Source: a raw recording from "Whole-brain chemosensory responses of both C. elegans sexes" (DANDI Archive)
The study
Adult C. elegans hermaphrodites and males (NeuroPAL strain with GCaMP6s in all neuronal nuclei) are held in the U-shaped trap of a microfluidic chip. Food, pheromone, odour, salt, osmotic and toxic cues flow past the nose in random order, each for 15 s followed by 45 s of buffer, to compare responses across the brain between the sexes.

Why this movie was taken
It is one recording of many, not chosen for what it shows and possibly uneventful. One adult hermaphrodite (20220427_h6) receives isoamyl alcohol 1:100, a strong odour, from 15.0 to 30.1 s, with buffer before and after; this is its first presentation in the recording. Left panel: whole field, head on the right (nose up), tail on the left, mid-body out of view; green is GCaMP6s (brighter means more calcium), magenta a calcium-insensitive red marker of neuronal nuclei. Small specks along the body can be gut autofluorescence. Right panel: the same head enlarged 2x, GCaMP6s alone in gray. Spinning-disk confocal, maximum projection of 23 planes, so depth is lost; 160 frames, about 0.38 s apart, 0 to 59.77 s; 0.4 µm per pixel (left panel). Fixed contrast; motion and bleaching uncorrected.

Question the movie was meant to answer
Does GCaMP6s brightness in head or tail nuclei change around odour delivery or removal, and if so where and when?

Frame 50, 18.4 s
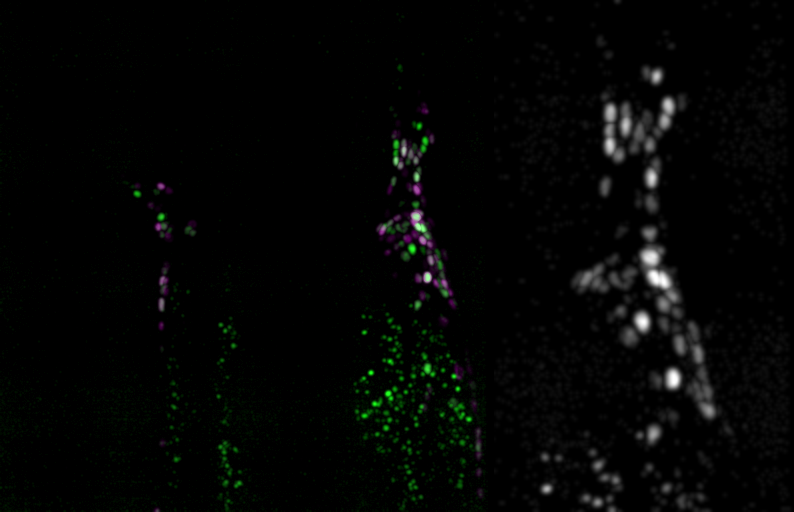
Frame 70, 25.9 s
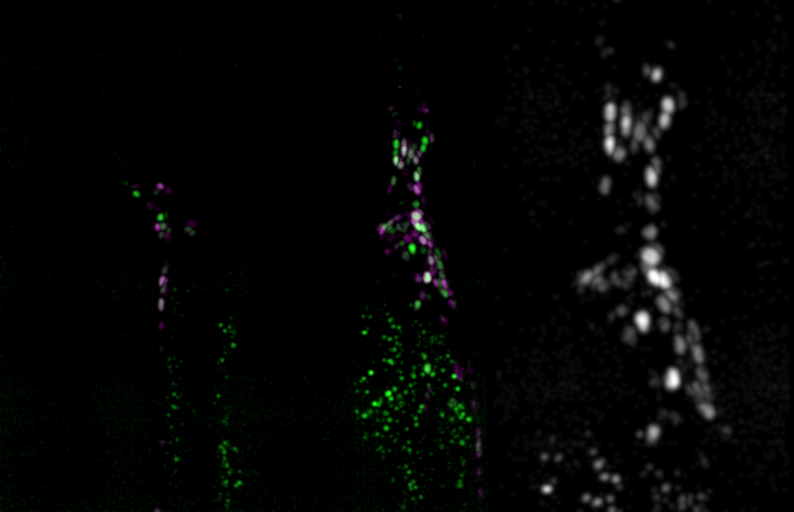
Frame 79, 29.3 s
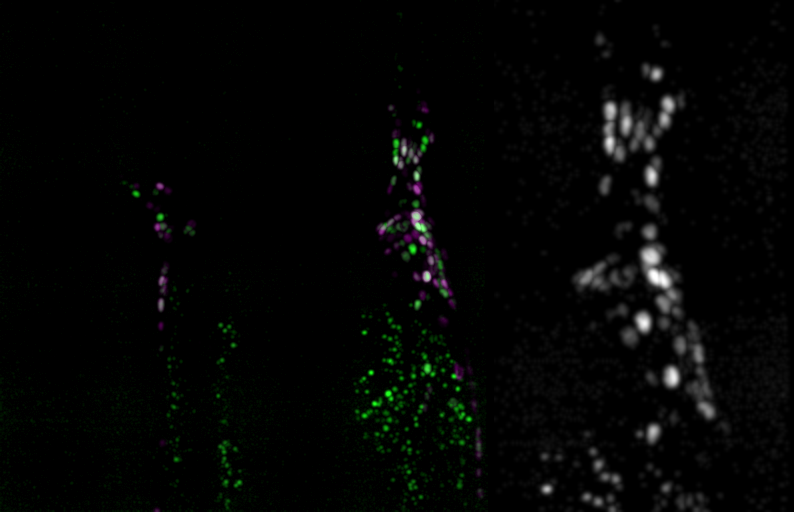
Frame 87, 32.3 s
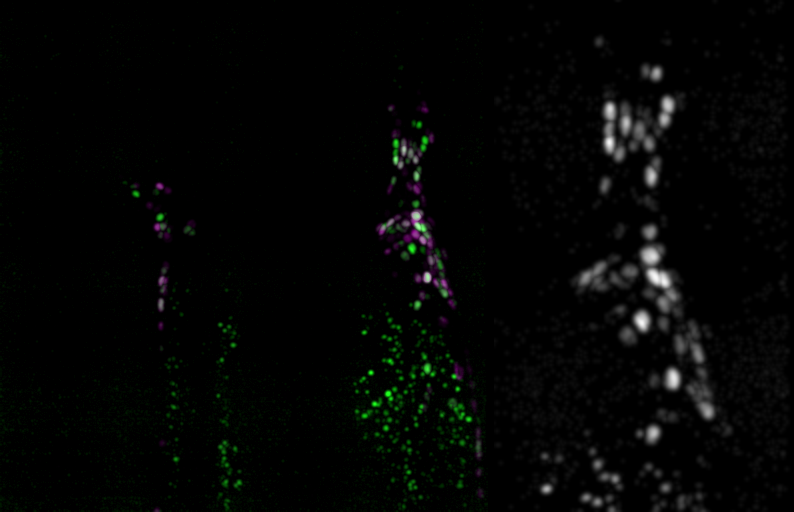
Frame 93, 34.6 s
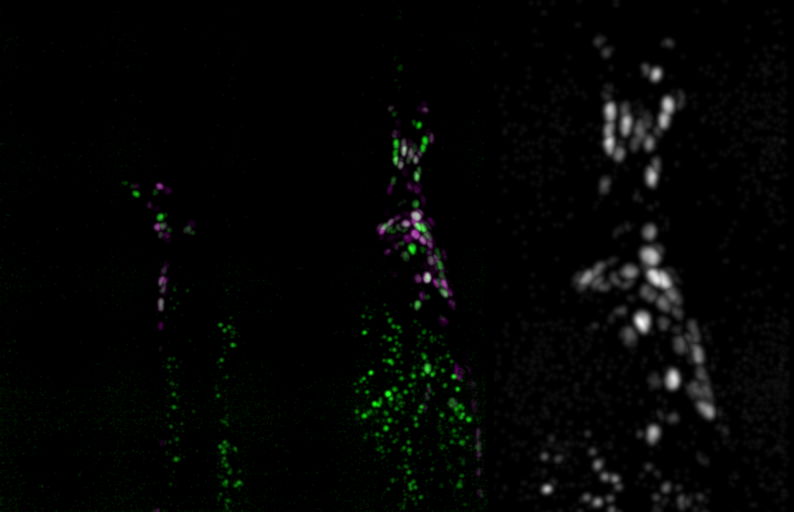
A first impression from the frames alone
The 'calcium-insensitive' marker follows the odour more strongly than GCaMP6s in all three responding neurons. Seen: the marker signal appears in the sparse-zone nucleus during odour and vanishes after removal, then rises in the two off-responding nuclei. The notes record larger proportional changes than in GCaMP6s, while adjacent nuclei keep their place. A structural nuclear marker should not do this. Inference: the channels may be exchanged, with some calcium signal spilling into the channel labelled GCaMP6s, or GCaMP6s light may leak into the red channel. Simple leak predicts a smaller change in the marker, not a larger one, unless these cells express little marker. Against an exchange, the gut granules are strong in the channel labelled GCaMP6s, where gut autofluorescence is usually expected. If the labels are exchanged, many inhibitory or graded responses may have been missed by reading the wrong channel.

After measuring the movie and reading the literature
Colour labels in this worm movie look swapped
In this movie the colour captioned as a calcium-blind marker follows the odour in three nerve-cell nuclei far more strongly than the colour captioned as the calcium sensor, most likely because the two labels were exchanged when the movie was made, although this could not be checked against the microscope's own channel records.

First, the limit: the test that would settle this, reading channel order and filters from the raw file, could not be run; the record leaves these fields blank. What follows is indirect.

The odour responses are real in the pixels. One nucleus rises during isoamyl alcohol from 1.9 to 29.9 in the channel captioned 'marker' and from 0.11 to 1.29 in 'GCaMP6s'. Two others rise on removal, 3.2 to 20.0 and 12.2 to 28.5 against 0.66 to 1.68 and 0.33 to 0.93. In raw units the 'marker' wins in 3 of 3 nuclei; in fold change in 2 of 3. Drift stays within 0.7 px and neighbours hold their place.

A structural marker should not behave so. Leak of sensor light into it is excluded: at the slope this needs, 64 of 67 unsaturated head spots in six movies would have a negative marker. The 'marker' fluctuates strongly in 6 of 6 movies, and varies more than 'GCaMP6s' in 49 of 67 head spots visible in both. Exchanged captions, with a few percent of sensor light spilling into the reference channel, explain this most simply; about 80% likely. Where the exchange arose is inference.

Several measurements weaken the case. Gut granules are stronger in 'GCaMP6s'. Spots varying in one channel only are few, 4 of 67 for 'marker' and 1 of 67 for 'GCaMP6s'. In one movie (other5) 'marker' varies more in only 4 of 11 spots, and in the main movie the medians are about equal. One spill coefficient fits poorly: r2 0.25-0.79, a negative reference in 108 of 296 spots, and only 72 of 98 changing spots correlate above 0.7. Some large 'marker' steps have almost no copy. Maximum projection and display clipping can cause such scatter, but that was not tested in raw planes. A mixed channel remains possible (about 8%).

Locking to the stimulus is shown only for three nuclei in the main movie. Elsewhere, steps at delivery or removal were not above pseudo-onset background apart from a marginal excess in one movie.

The biology looks ordinary: rises on removal of 1% isoamyl alcohol are known for AWB and AWC (PMC8600271), though cells were not identified here. If the captions are exchanged, the gray head panel, captioned GCaMP6s, shows mainly the reference, and 'GCaMP6s' readings from these six movies should be checked against magenta. Whether responses were missed is untested. The source paper was not found, and nothing suggests that its authors used the wrong channel.

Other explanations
1. GCaMP (G) leaking into a true marker (M): needs M/G of 15 or more in every G-bright spot for the three nuclei; a nucleus with G 5.89 has M 4.12, and 64 of 67 head spots forbid it. About 2%.
2. Axial or lateral shift bringing bright nuclei into view: drift at most 0.7 px, neighbours steady, change present in both channels and timed to odour on and off. Not checked in raw planes. About 3%.
3. Photoconverted red GCaMP (PMC4575167): retains calcium response but with reduced sensitivity, so it does not predict a stronger red signal. About 2%.
4. M is a mixed channel (e.g. marker plus directly excited calcium signal, or a session-specific filter set) rather than a clean exchange: would explain the variable spill and the granules. About 8%.
5. The deposit or the authors' traces used the wrong channel, or an undocumented red indicator: no evidence. About 5%.

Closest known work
Nearest, opened (passages): PMC8600271. AWB and AWC calcium or currents fall with 1% isoamyl alcohol and rise on removal. Same: two nuclei rise after removal of 1:100. Differs: identified single neurons, properly assigned indicator; I did not identify cells. Nothing new is left in the biology; what is left is the labelling problem.
PMC4575167 (opened, passages): green-to-red GCaMP conversion, calcium response kept but reduced. Differs: here the 'red' signal is the stronger.
PMC11228852 (opened, passages): NeuroPAL with GCaMP6s, nuclei segmented on tagRFP-T; the normal use of a red channel; no swap in the passages read.
PMC9518861 (opened, a check: no match for bleed-through words; abstract): assumes the red channel carries no neural signal, the assumption that fails here as captioned.

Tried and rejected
Leak of G into M; drift or focus; photoconversion. Pixel-wise lower edge of G/M as a spill estimate: set by the display clip, not used. A '0 of 62 G-only' count: kept out of the argument because the spots include gut granules; head-only repeat gives 1 of 67, and 4 of 67 the other way. Stimulus-locking of M across movies against pseudo-onsets: not above background; that test also drops saturated nuclei, including the main ON nucleus, so it is insensitive. Corrected from my first draft: the leak test total is 212, not 214, and nucleus (412,249) is bright but not the brightest in G.
Projection: taking the maximum over 23 planes separately in each channel can mix depths, hide small changes under brighter overlying nuclei and make the spill slope vary. It could produce the scatter in slope, but hardly co-located steps timed to the odour in both channels. Display clipping hides low G and high M. Excerpting one 60 s clip leaves no baseline without stimulus.

